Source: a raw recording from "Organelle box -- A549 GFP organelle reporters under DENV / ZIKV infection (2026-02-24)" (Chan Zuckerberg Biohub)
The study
Live human lung adenocarcinoma cells (A549), each well carrying one GFP-tagged organelle marker, were imaged in 3D every 6 h on a spinning-disk confocal in two uninfected wells, one Dengue-infected well and one Zika-infected well. Filming began a few hours after virus was added to the infected wells; no dose is given.

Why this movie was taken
It is one field of uninfected control well B4, part of a systematic collection (for this marker, 17 uninfected, 9 Dengue and 9 Zika fields) and not chosen for any event. Left: GFP-tagged ATG101, a marker for autophagosome formation sites, as a maximum projection that may not span the cells' whole depth. Right: label-free phase of the same field, one plane. There are only 4 frames, at 0, 6, 12 and 18 h after the first; cells can move, divide or detach unseen between them. Scale 0.352 µm per pixel. Fluorescence is shown at fixed contrast with gamma 0.7, and the brightest parts can saturate. Bleaching, drift and focus are not corrected. Nucleus and membrane predictions are not shown. Fields of one well may overlap and are not independent replicates.

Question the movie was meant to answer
In uninfected cells, what do the ATG101 signal and the cells' shape, number and arrangement look like over 18 h, as a baseline for the infected wells?

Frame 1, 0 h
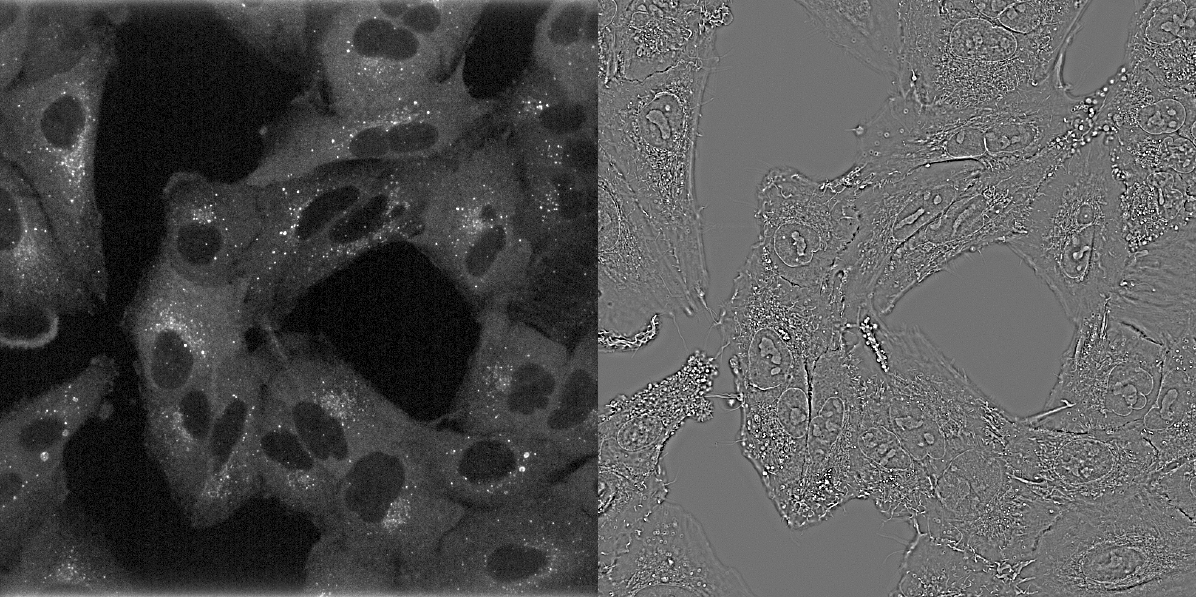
These uninfected A549 lung carcinoma cells are keeping a low level of autophagy machinery engaged while they spread as an incomplete epithelial sheet. ATG101 binds ATG13 and stabilises it within the ULK1 complex, with FIP200. From other work, active mTORC1 restrains this complex in fed cells (PMC5869855); when nutrients fall, it gathers on ER-associated sites and starts phagophore formation, usually for minutes at a time. Dengue and Zika remodel ER membranes and alter autophagy, so this well supplies the uninfected baseline.

Most ATG101 is a diffuse cytosolic pool excluded from nuclei, and its level differs between neighbours, probably through unequal expression. On top of it, most cells carry puncta, many clustered on one side of the nucleus, where ER, Golgi and lysosomes crowd together. The puncta probably include initiation sites, but a single time point cannot separate these from aggregates or autofluorescent lysosomes, and they do not measure autophagic flux.

Most cells look attached and healthy: flat, with prominent nucleoli, touching neighbours around cell-free gaps that make up about a fifth of the field. A few, at the left edge and right of the central gap, are thicker and granular with rims of refractile beads, so this look is present from the start. Several nuclei lie in close pairs, suggesting recent division or binucleate cells. One nucleus beside the central gap is deeply lobed, and a neighbour has a small round satellite holding one nucleolus-like dot, suggesting earlier faulty mitoses. No cell is clearly rounded in mitosis.

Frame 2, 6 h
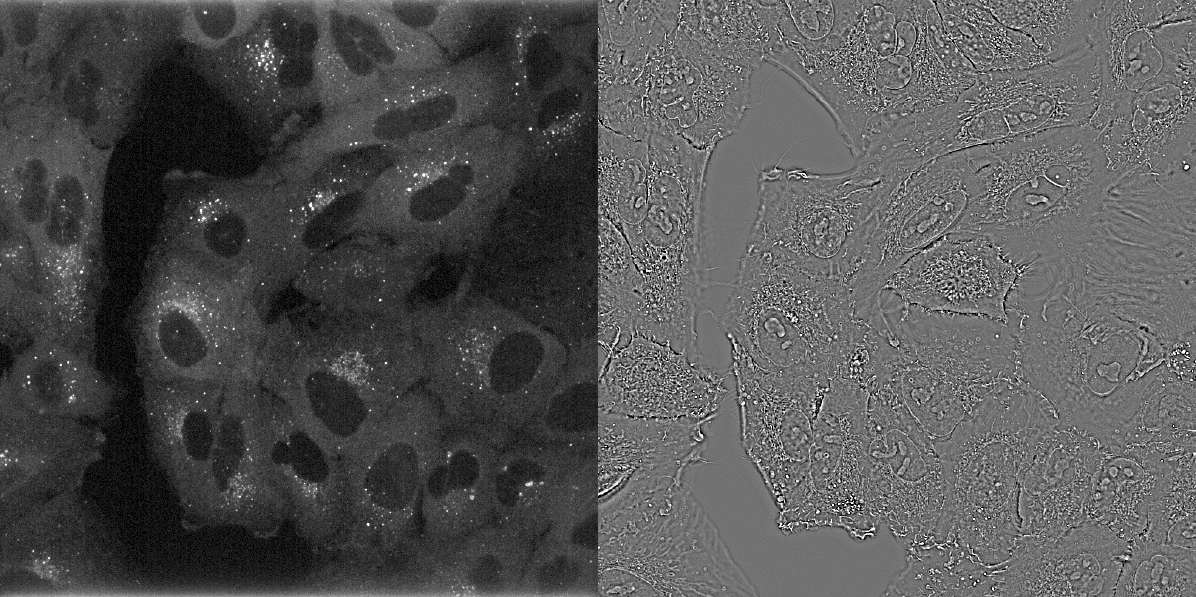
The A549 cells are closing the sheet: cell-free area has fallen from about 20% to 7% of the field. The central gap, roughly 60 µm across, is almost filled, leaving slits nearly without ATG101 where phase shows no clear bare edge, so very thin lamellae may already cross them. The cleft on its left has narrowed. Neighbours have probably spread and crawled in by actin-driven protrusion; filling this fast needs no division. Cell number may also have risen, but cells can enter the field or divide unseen over 6 h. One compact, granular cell with spiky edges now sits in the former gap. Its cytosolic ATG101 matches its immediate neighbours, but its puncta are few and its nucleus hard to resolve, as in a thick cell. It could be a recent arrival still spreading, a cell pulling back onto retraction fibres, or one near mitosis. A similar granular cell at the left edge carries bright puncta, so the shape does not dictate the ATG101 pattern.

ATG101 keeps the same organisation: a nucleus-excluded cytosolic pool with puncta gathered on one side of the nucleus, tighter in some cells. The number of puncta in the field is about unchanged, so they are somewhat sparser per cell area. That argues against a broad autophagy response to crowding, although individual puncta would probably have turned over. Some close nuclear pairs persist, favouring binucleate cells or stable neighbours over daughters about to separate. Other nuclei are clearly lobed, one into about three rounded parts.

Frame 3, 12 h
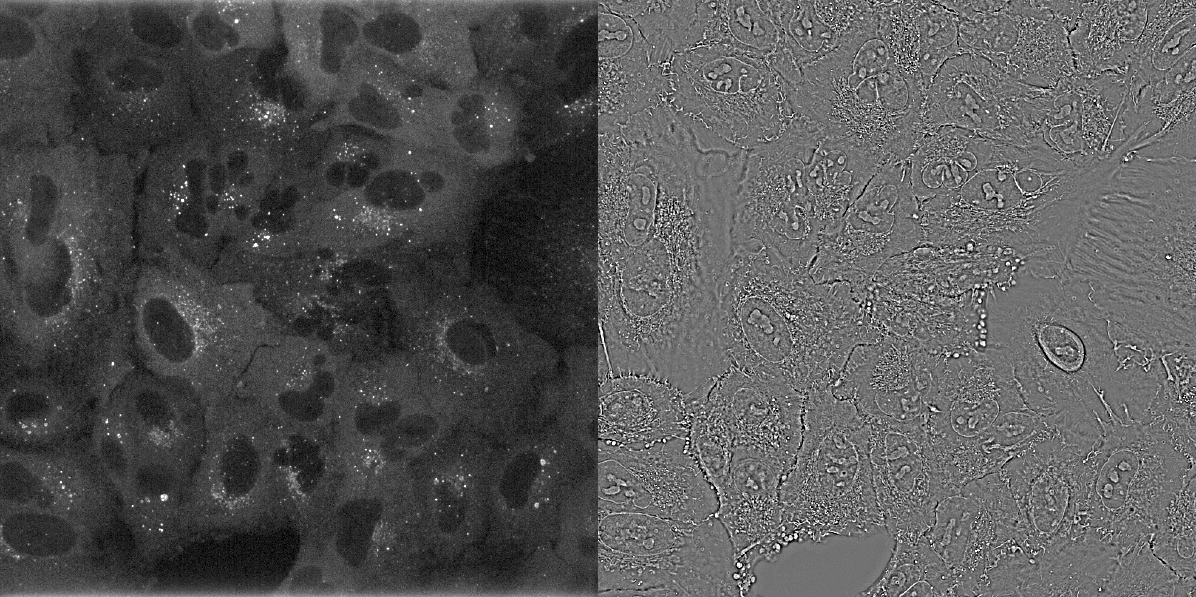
The A549 cells have nearly sealed the sheet: cells from both sides of the long cleft have met along a thin seam, leaving one cell-free pocket about 50 µm wide at its lower end. Crawling and spreading probably did most of this, with any contribution from division unseen.

Lobed nuclei, present since 0 h, are joined by a more broken-up example beside the closed cleft, where smooth oval nuclei lay at 6 h: a cluster of small rounded compartments that exclude ATG101. Phase shows nucleolus-like bodies and envelope outlines in several of them, favouring nuclear fragments over vacuoles. A faulty mitosis in the unseen interval could have made them, though deep lobing of one nucleus remains possible. Virus was not added here, so such nuclei belong to the baseline. Some "pairs" I noted earlier may be lobes of one nucleus. Nearby, the round satellite with its single dot still accompanies a large oval nucleus, as at 0 and 6 h.

These cells stay spread and keep cytosolic ATG101, arguing against late apoptosis. A recognisable bright neighbour keeps its oval nucleus while its puncta shift around it, so ATG101 clusters are repositioned without obvious broad recruitment. Where the compact, granular cell lay, phase now shows two adjoining bead-edged territories with several ATG101-excluding compartments and two groups of puncta. This is probably more than one cell, perhaps daughters or overlapping neighbours. The patch is now dimmer in ATG101 than the brighter cells around it, and its beaded rims suggest retraction or stress.

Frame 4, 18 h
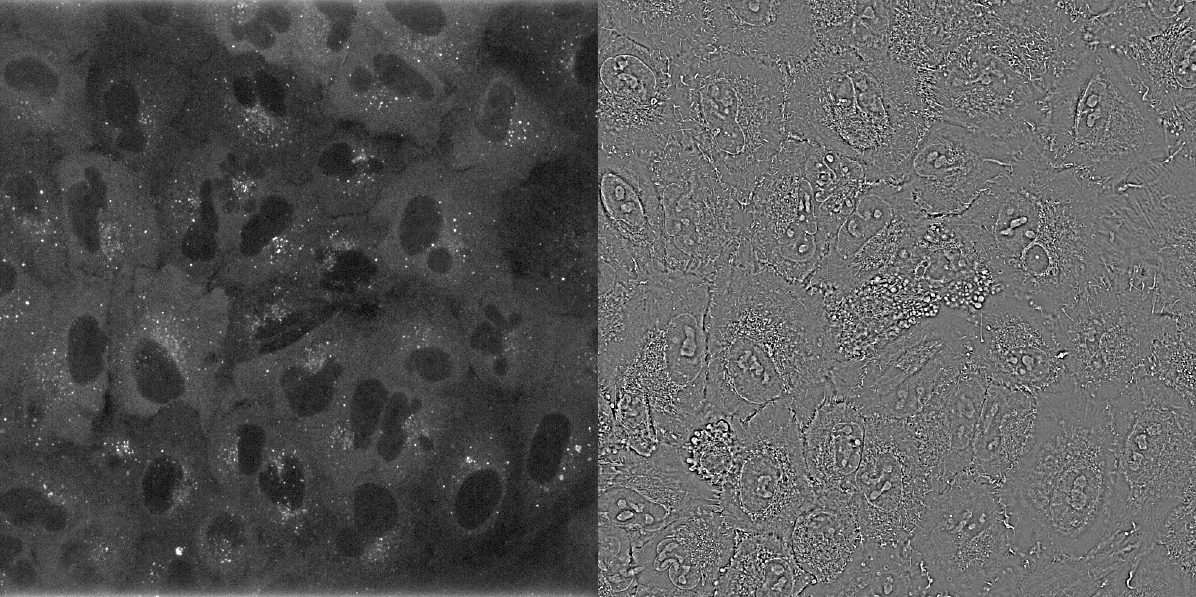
The A549 cells have now completed the sheet: neighbours have grown over the last open pocket at the bottom, and cell borders meet almost everywhere. The dark area at the right is not a gap; phase shows a thin, spread cell with little ATG101. Its dim territory, which widened between 0 and 6 h, has shrunk sharply, probably because brighter neighbours pressed in or overlapped it.

The bead-edged patch in the former central gap is now coarser, crowded with refractile vesicles or blebs and squeezed between spreading neighbours. It still holds two ATG101-excluding nuclear areas, one elongated and one lobed, each with its own puncta, so it probably contains two stressed or retracting cells. Death is possible but not shown: a bead-crowded cell at the left edge at 0 h was followed there by intact granular cells. A beaded, rounded body about 16 µm wide at lower left has a granular rim around a nucleus-like centre, with cytosolic ATG101 and a tight group of puncta at its site. A granular cell lay about there at 12 h, so this is probably that cell contracting rather than a fragment.

Above and to the right of the beaded patch, one cell keeps its large oval nucleus and the round satellite, recognisable since 0 h by its single dot. It has shifted around the nucleus and now measures about 8 µm, supporting a micronucleus or small second nucleus that persists without killing its host.

ATG101 still forms a cytosolic pool with juxtanuclear puncta, and confluence brings no sheet-wide recruitment. Typical cytosolic signal has not fallen, and the field holds about as many puncta as at 0 h, spread over more cells. The brightest perinuclear signal is slightly lower, perhaps from bleaching or focus, and flux remains unmeasured.

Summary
These A549 cells closed an incomplete sheet while ATG101 kept one basic arrangement. ATG101 works with ATG13 and FIP200 in the ULK1 complex, which starts autophagosome formation. From other work, the complex is restrained in fed cells and gathers at ER-associated sites when nutrients fall (PMC5869855).

At 0 h, spread cells bordered open gaps covering about 20% of the field. By 6 h (7%), they had nearly filled the central gap; by 12 h (about 1%), they had met across the left cleft; and by 18 h, they had covered the last pocket. Crawling and spreading probably did most of this. Division may have contributed, but none was caught.

Throughout, ATG101 formed a nucleus-excluded cytosolic pool with puncta, often juxtanuclear. No sheet-wide recruitment accompanied crowding. Typical cytosolic signal did not fall, and the number of puncta in the field stayed about constant, so their density per cell area fell by roughly a fifth, mostly before 6 h. A compact, granular cell at 6 h was followed by a dimmer, bead-edged patch, probably two cells, that became coarsely vesicular by 18 h while neighbours stayed spread.

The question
Partly answered. All four frames show the ATG101 baseline: a diffuse cytosolic pool that varies between cells, dark nuclei, and scattered or juxtanuclear puncta without broad recruitment. Phase shows flat, mostly healthy cells going from a gapped sheet at 0 h to confluence at 18 h. A rough count gives about 30 nuclei at 0 h and 40 at 18 h, but lobed nuclei, overlap and movement across the edges prevent a division rate. Six-hour gaps hide the turnover of puncta, and flux is unmeasured. Two other control fields, one in the same well and one in the other, also filled their gaps (about 29% to none, and 32% to 10%) and became sparser in puncta per cell area overall. So infected wells need comparison at matched times and densities; three fields do not define the control range.

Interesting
1. Lobed nuclei and small ATG101-excluding compartments were present at 0 h and conspicuous at 12 and 18 h, so imaging cannot explain them all. Nucleolus-like bodies in several compartments favour missegregation and micronuclei over vacuoles. One round satellite with a single dot appears beside its oval nucleus in all four frames. I am fairly confident that these are nuclear, less so of how they formed. A DNA and lamin stain, with unimaged controls, would test this.

2. The beaded patch's coarse vesicles at 18 h suggest stress or retraction, with moderate confidence; early death is possible, but similar bead-rimmed cells were present at 0 h. The 6 h cell had ordinary cytosolic ATG101, so low signal came later or belongs to another cell. It may have divided unseen. Frequent imaging with annexin V, a caspase reporter, a membrane-integrity dye and a DNA marker would separate these.

3. The cell on the right looks thin and has little ATG101, with parallel striations in phase at 0, 6 and 12 h, fainter at 18 h. It may express little tagged protein, or thinness may lower its projected signal. The striations could be stress fibres or membrane folds. I am confident that it is dim, but not why. Volume-normalised GFP, a cytosolic reference dye and actin staining would help.

